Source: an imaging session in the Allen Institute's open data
# A thin sheet of direction cells, and a lopsided detector of conflicting motion, in mouse visual cortex

In one column of one mouse's primary visual cortex, the direction of moving dots was signalled mainly by a thin sheet of neurons. At 203 and 241 µm below the surface, seven cells in ten preferred a direction. Above and below, three in ten did. The sheet kept producing faint, coordinated direction signals when the screen was black.

A smaller group of cells, commonest at the greatest depth imaged, did something less expected. They responded weakly to a patch of moving dots and weakly to a uniformly moving field, but fired strongly when a patch moved against its background. They were also lopsided. A leftward patch on a rightward background drove them hard, and the mirror image of that display had no special effect.

## The circuit and the experiment

A visual system has two opposing jobs to do with motion. It must pool signals across space to find out which way the scene is moving, and compare signals across space to find things that move differently from the scene. Neurons in primary visual cortex (V1) are well placed for both. Each is driven from a small region, its receptive field, and is influenced by what surrounds that region.

The mouse, a five-month-old male, made the calcium indicator jGCaMP8s in the cell bodies of its neurons, so excitatory and inhibitory cells are mixed here and cannot be told apart. A two-photon microscope at the Allen Institute followed 3,617 cells for 69 minutes, about 11 times a second. They lay in eight planes, each 400 µm wide, stacked from 42 to 322 µm deep.

The mouse watched passively. It saw small gratings that mapped receptive fields, large drifting gratings, two minutes each of grey and black screen, and then 2,024 one-second displays of dots, apparently bright on black, moving at a single speed. The dots formed a central patch alone, a uniform field, or a patch moving one way on a background moving another. All, 60% or none of the dots moved together. Results below concern fully coherent motion unless stated. The patch was roughly 25° across, assuming the usual screen geometry. The typical receptive field was 14° wide and lay 10° left of the screen's centre, so the column looked at the patch and its left border.

Activity is inferred from calcium and given in arbitrary units. The groups described below idle at 11–15 on a long blank screen and dip to about 5 between displays. No record of running or eye position was available.

## 1. Direction cells are packed into a band

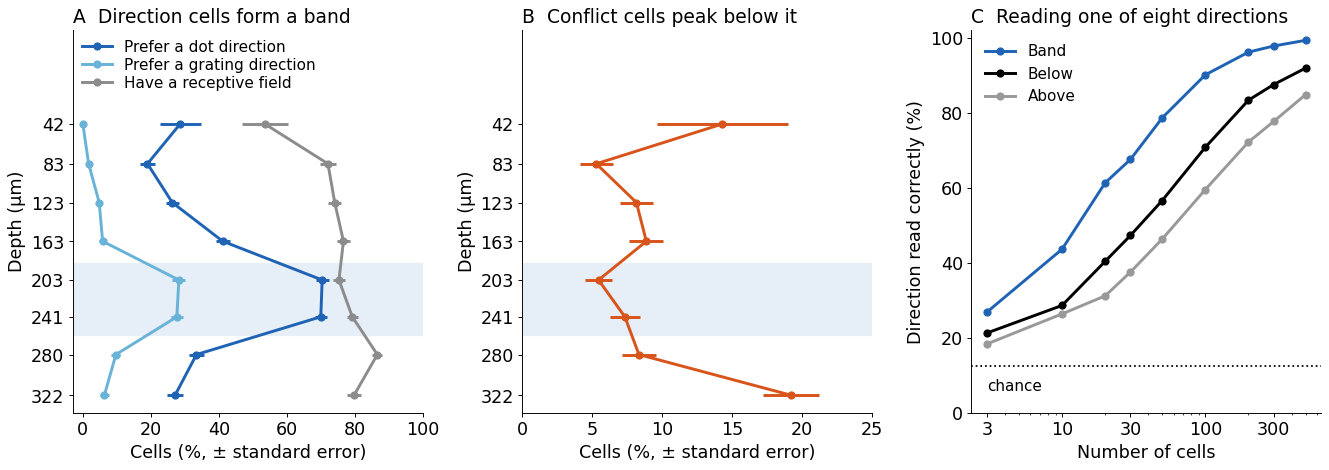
In the two planes at 203 and 241 µm, 70% of 1,193 cells preferred one direction of a uniform dot field, by a criterion that 1% would pass by chance (panel A). The share was 30% at 83–163 µm and 31% at 280–322 µm. The lower border was abrupt, falling from 70% to 33% within about 40 µm. Gratings revealed the same band independently: 28% of its cells preferred a grating direction, against 6% elsewhere. Of 371 cells tuned to both stimuli, 89% had preferences that agreed within 45°.

The band was not simply where cells were easiest to see. Receptive fields were detectable in 77% of cells inside it and 77% outside it. Among cells of comparable signal quality, the band always held about twice the share of direction cells or more. It was present in all four quarters of the imaged area and in both halves of the dot presentation.

Tuning in the band was broad but deep. Its direction cells averaged 71 units for their preferred direction, 49 at 45° away and 17 at right angles. For the opposite direction they averaged 5, a third of their level on a long black screen. Incoherent dots gave 25. Neighbouring cells had almost unrelated preferences, so the sheet held no evident map of direction. Across all depths, rightward cells outnumbered leftward cells by 283 to 168.

Earlier imaging found that direction selectivity in mouse V1 rises with depth from layer 2 to layer 4 (eNeuro 2020, PMC7092962). The rise is reproduced here, and the steep fall beneath it is the surprise. By nominal depth the band is lower layer 2/3. However, cell bodies at 322 µm were large, about 120 µm² in outline against 80 µm² in the band and just above it. If that plane was nearing layer 5, the band could include layer 4. A plausible guess is that its cells receive a depth-restricted input, perhaps from the thalamus, that suits motion at the speeds shown.

## 2. Fifty cells in the band do the work of three hundred above it

Fifty randomly chosen band cells identified which of eight directions was shown on 79% of held-out trials, where chance is 12.5% (panel C above). A hundred reached 90%. The cells above the band needed 300 to reach 78%, and those below it needed between 100 and 200. The whole population made no errors on 176 trials and was 90% correct when only 60% of the dots moved together. It read the patch's direction on a moving background 70% of the time.

This accuracy came from parts that looked sparse and unreliable, although calcium imaging misses weak firing. During a typical display, 8% of cells produced a large calcium event, meaning one over three times their noise level. The most active 6% supplied half of that display's activity. The median cell produced three large events a minute during the dot displays and one a minute on a blank screen. Even a direction cell in the band produced one on only 33% of its preferred trials, against 2% of opposite trials.

Pooling probably works because the cells fail largely independently. The trial-to-trial fluctuations of two well-separated cells correlated by only 0.018 on average.

## 3. Direction cells blend the background with the patch

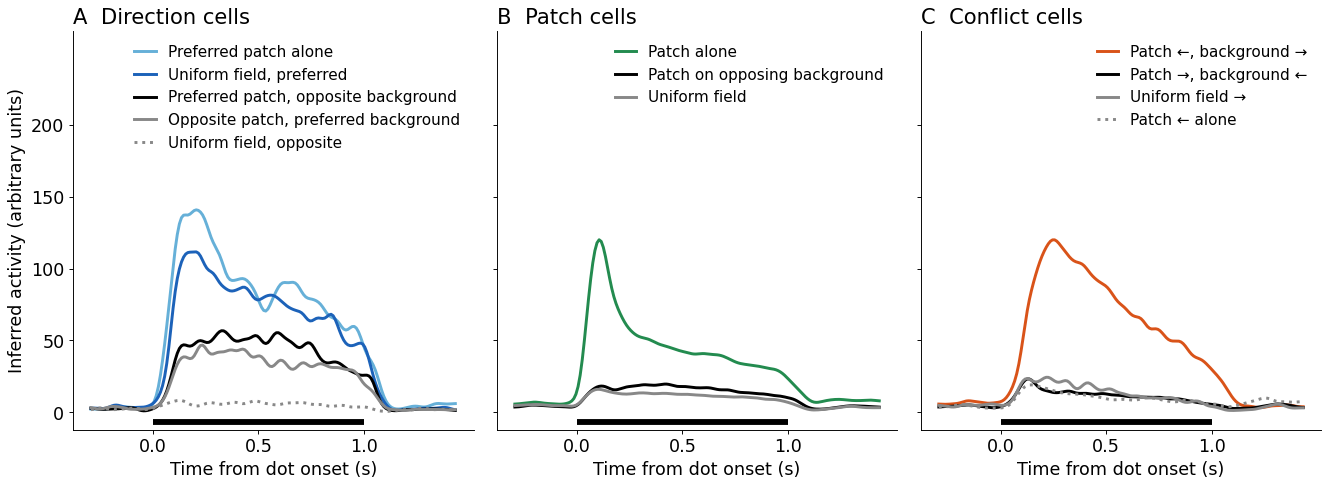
The figure shows three kinds of response to the same displays; the black bar marks the dots. The kinds are descriptions of behaviour, and some cells belong to two.

A cell built to pick out moving objects should fire more when the background opposes the patch. The band's direction cells did the reverse (panel A). About 150 had receptive fields within 10° of the patch centre and were tuned to the patch alone. They gave 75 units when patch and background both moved their preferred way. They gave 46 when the background was reversed, 33 when the patch was reversed, and 6 when both were. Three quarters of the cells preferred agreement to opposition. The 41 best-centred cells behaved similarly, with 73 against 53.

A matching background added nothing, however. The preferred patch on an empty screen already gave 88 units, and about 105 in the best-centred cells. Instead, a background that disagreed pulled the response towards its own direction. It halved the response to a preferred patch, and doubled the response to a patch moving the wrong way, from 16 to 33.

This differs from the mouse superior colliculus, where superficial excitatory neurons are suppressed by a matching surround and boosted by an opposing one (eLife 2018, PMC6050041). One explanation is that these cortical cells gather motion from beyond the patch, through the fringes of their receptive fields or through similarly tuned neighbours, while broad suppression cancels the extra drive from a full field. The result resembles an average, suited to reporting the overall flow.

## 4. Patch cells are shut down by a background of dots

A second group, 589 cells or 16% of the total, responded at least twice as strongly to the lone patch as to a full field (panel B). They made up 32% of cells with receptive fields near the patch centre and 7% of those with fields more than 20° away. They occurred at every depth.

On trials not used to identify them, they gave 46 units to the patch and 11 to the uniform field. Over a quarter preferred one patch direction, but as a group they cared little about coherence: a patch of incoherent dots gave 45, and a field of incoherent dots suppressed them just as fully. An opposing background brought a real but tiny release, from 11 to 13. Together these cells signal that something small is present on an empty screen, and they largely lose it once the background is textured and moving.

They were the fastest of the three groups, reaching half their peak about 55 ms after the dots appeared. Yet with a background present, even their first burst was almost entirely missing. Somatostatin interneurons are known to contribute to surround suppression in mouse V1 (Adesnik and colleagues, 2012), but inhibition that arrived late would let an initial burst through. The suppression may be inherited from the retina or thalamus, or come from local inhibition with a lag too short for this imaging to resolve. The full field also appears to have brightened the screen, so some of it could be a response to overall light level.

## 5. Conflict cells fire when patch and background disagree

A third group, 315 cells or 9%, fired more to a patch moving against its background than to the patch alone or to a uniform field moving in either of the two directions. Shuffled trials yielded fewer than one such cell per background direction. Fewer than one in ten were also patch cells.

Most of them responded to a rightward background (panel C above). On trials not used to identify them, these cells gave 64 units when the patch moved leftward or obliquely leftward against it. The background as a uniform field gave 13, and the patch alone gave 11. Above the level between displays, the combination evoked four times the sum of those two responses. The group was dependable: on 28 of 33 conflict trials it exceeded a level reached on only 1% of lone-patch and uniform-field trials. With 60% coherence the effect shrank but survived, at 43 against 20.

Conflict cells were slow. They reached half their peak at about 135 ms (95% interval 117–182), compared with 95 ms for the band's direction cells. They were commonest in the deepest plane, where they made up 19% of cells, against 6% in the band and 8% just above or below it. Eight of the 56 cells in the shallowest plane, presumably layer 1 interneurons, also qualified, but most responded so faintly that stray signal from the deepest plane, imaged at the same instant, could explain them.

The cells' own receptive fields said little about whether they took part. Conflict cells formed 10% of cells with fields near the patch centre and 9% of those with fields more than 20° away. Position in the cortex mattered more: they formed 14% of the third of the column that mapped closest to the patch, and 4% of the farthest third. They showed no significant clustering into narrower vertical columns.

A general jolt of arousal fits poorly, because the rest of the population was no more active on these trials, at 19 units against 22 for the uniform rightward field. Glow from surrounding tissue fits poorly too. Conflict raised the fluorescence response of the cell bodies nearly fourfold over the uniform field, and that of the tissue around them by about a quarter. The response appeared both when layer 1 had just been quiet and when it had been active, a rough stand-in for alertness, although it weakened by about 30% in the last third of the dot displays.

The delay and the loose tie to receptive fields suggest a second stage of processing. One guess is that these cells cross threshold only when two differently tuned pools of direction cells are active together. Another is that a higher visual area detects the conflict and sends the result back to this part of the map. A third needs no second motion at all: a rightward background might excite the cells while rightward motion in the centre silences them. The background was never shown around an empty hole, which would test this.

## 6. The conflict signal is lopsided

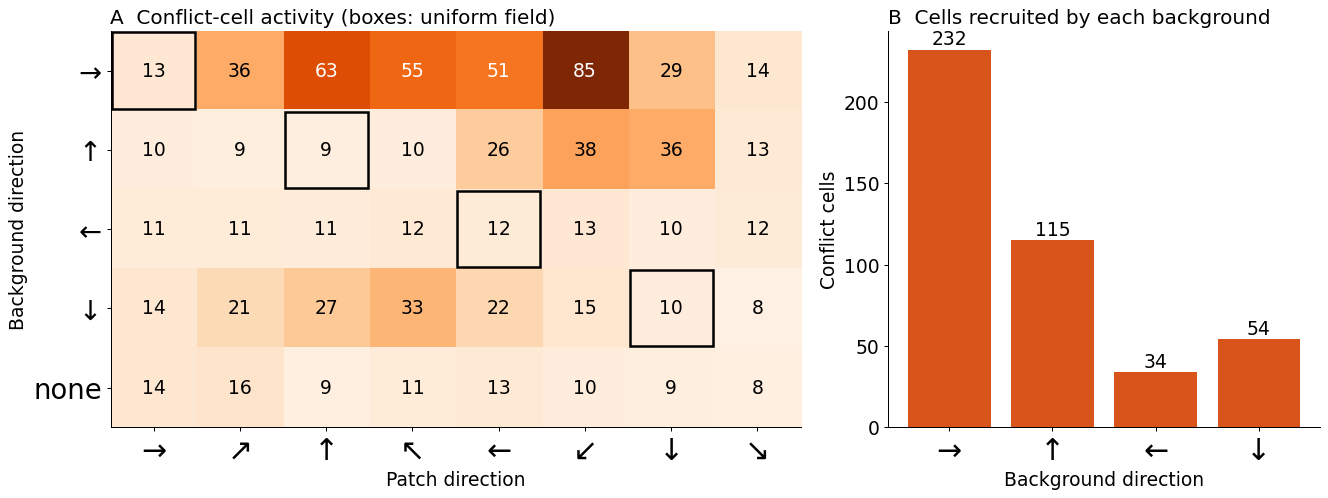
Panel A shows the rightward-background conflict cells across all combinations, again on trials not used to identify them. They accepted a wide range of patch directions, and straight upward worked at least as well as directly opposite. They also responded, at about half strength, to opposing patches on upward and downward backgrounds. On a leftward background, no patch direction lifted them above 13 units. That display has the same border, with dots appearing and vanishing along it, so the border alone cannot be what excites them.

No equally large group covered the missing case (panel B). A rightward background recruited 232 conflict cells, an upward one 115, a downward one 54 and a leftward one 34, with some cells counted more than once.

Several readings remain open. With the usual placement of the screen, rightward means front to back, the way the world flows past a mouse moving forward. Something moving against that flow is likely to be moving by itself, and the cells might be specialised for it. They might also simply amplify the column's surplus of rightward cells, or be affected by eye movements that follow one background better than another.

Alternatively, the bias may reflect where this column looks. At the patch's left border, a rightward background and a leftward patch run into each other, whereas the mirror display pulls apart. The cells might detect converging motion. Among cells with fields well to the left, the rightward background recruited 34 and the leftward one a single cell; among cells with fields to the right, the counts were 13 and 7. The bias thus shrank on the right, but did not reverse as convergence predicts. Moving the patch to the other side of the receptive fields would test the idea.

The column carried at best a partial general signal that a figure is present. Its mean activity was the same, 18 units, for uniform fields and for patches on a background. The pattern across all cells distinguished opposing from uniform motion on 94–99% of trials for every background, but ordinary direction cells alone did almost as well, since the displays differ in local direction. A readout trained on three backgrounds was 82–89% correct on the fourth, or about 70% when that was the leftward one, where chance is 50%. Mice are known to be poor at finding figures defined only by opposing motion, and their visual cortex was reported to lack a texture-independent code for such figures (eLife 2023, PMC9981152). A detector that works for some pairings of direction and fails for others would be consistent with that.

## 7. The band signals motion when there is none

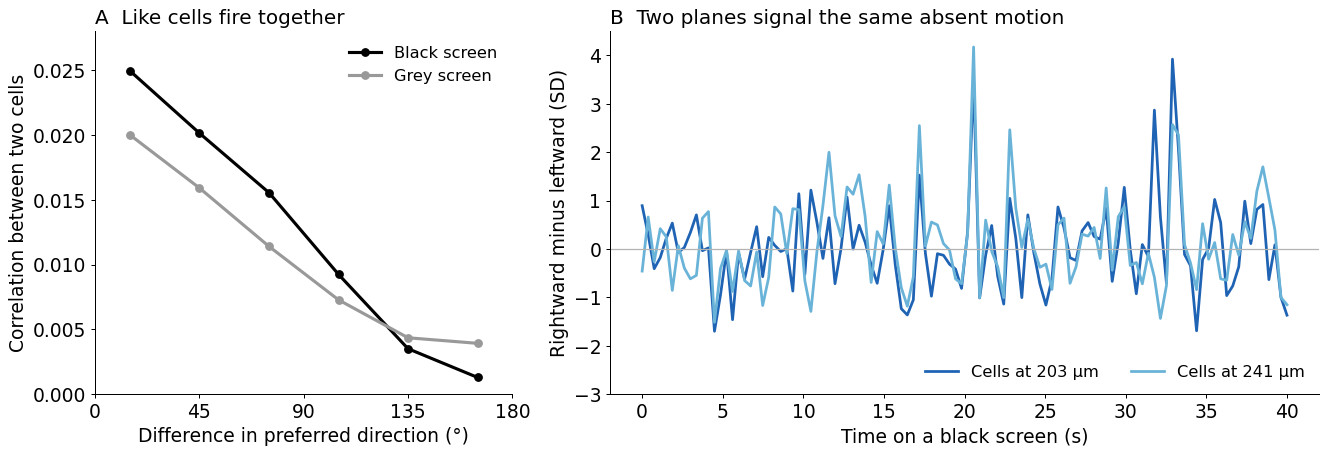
On the black screen, two direction cells in different planes of the band correlated by 0.025 if their preferences were within 30° of each other, and by 0.001 if they were nearly opposite (panel A). On the grey screen the values were 0.020 and 0.004. These pairs were at least 40 µm apart sideways, so they were not one cell seen twice.

Such small correlations add up over hundreds of cells. If each cell votes for its preferred direction, each plane yields a running estimate of motion. With nothing on the screen, the estimates from the two planes agreed, with a correlation of 0.66 on black and 0.57 on grey once overall activity was discounted (panel B). Shifting one plane in time never gave more than 0.12, and the tissue around the cells showed no such agreement. The phantom signals were brief, mostly gone within 0.4 seconds, and typically about a sixth as large as the response to real coherent dots.

Conflict cells also kept each other's company. They correlated by 0.019 on black and 0.023 on grey, nearly twice the value for other cells matched in depth and activity. Both blank periods came before the first dots of the session, so neither pattern is an echo of that day's dot displays.

Similarly tuned neurons in mouse visual cortex are known to connect preferentially (Nature 2025, PMC11981947). Such wiring, or shared direction-selective input, would shape random fluctuations into patterns resembling real motion. Eye movements are a rival that cannot be excluded. However, the agreement was about as strong for vertical as for horizontal signals, whereas the rapid eye movements of head-fixed mice are mostly horizontal.

## What the column seems to do

In this mouse, different cells answered different questions about the same dots. Patch cells reported first that something small stood alone. A sheet of direction cells then reported which way things were moving, blending motion across the patch's border. Last, a sparse group, scattered through the column but commonest in the deepest plane, reported certain kinds of disagreement between patch and background. The order in time is measured, each group on the display that suited it; that one group feeds the next is a guess. Whether the sheet's sharp borders and the conflict cells' bias hold for other animals, other dot speeds and other parts of the visual field cannot be learned from one session.

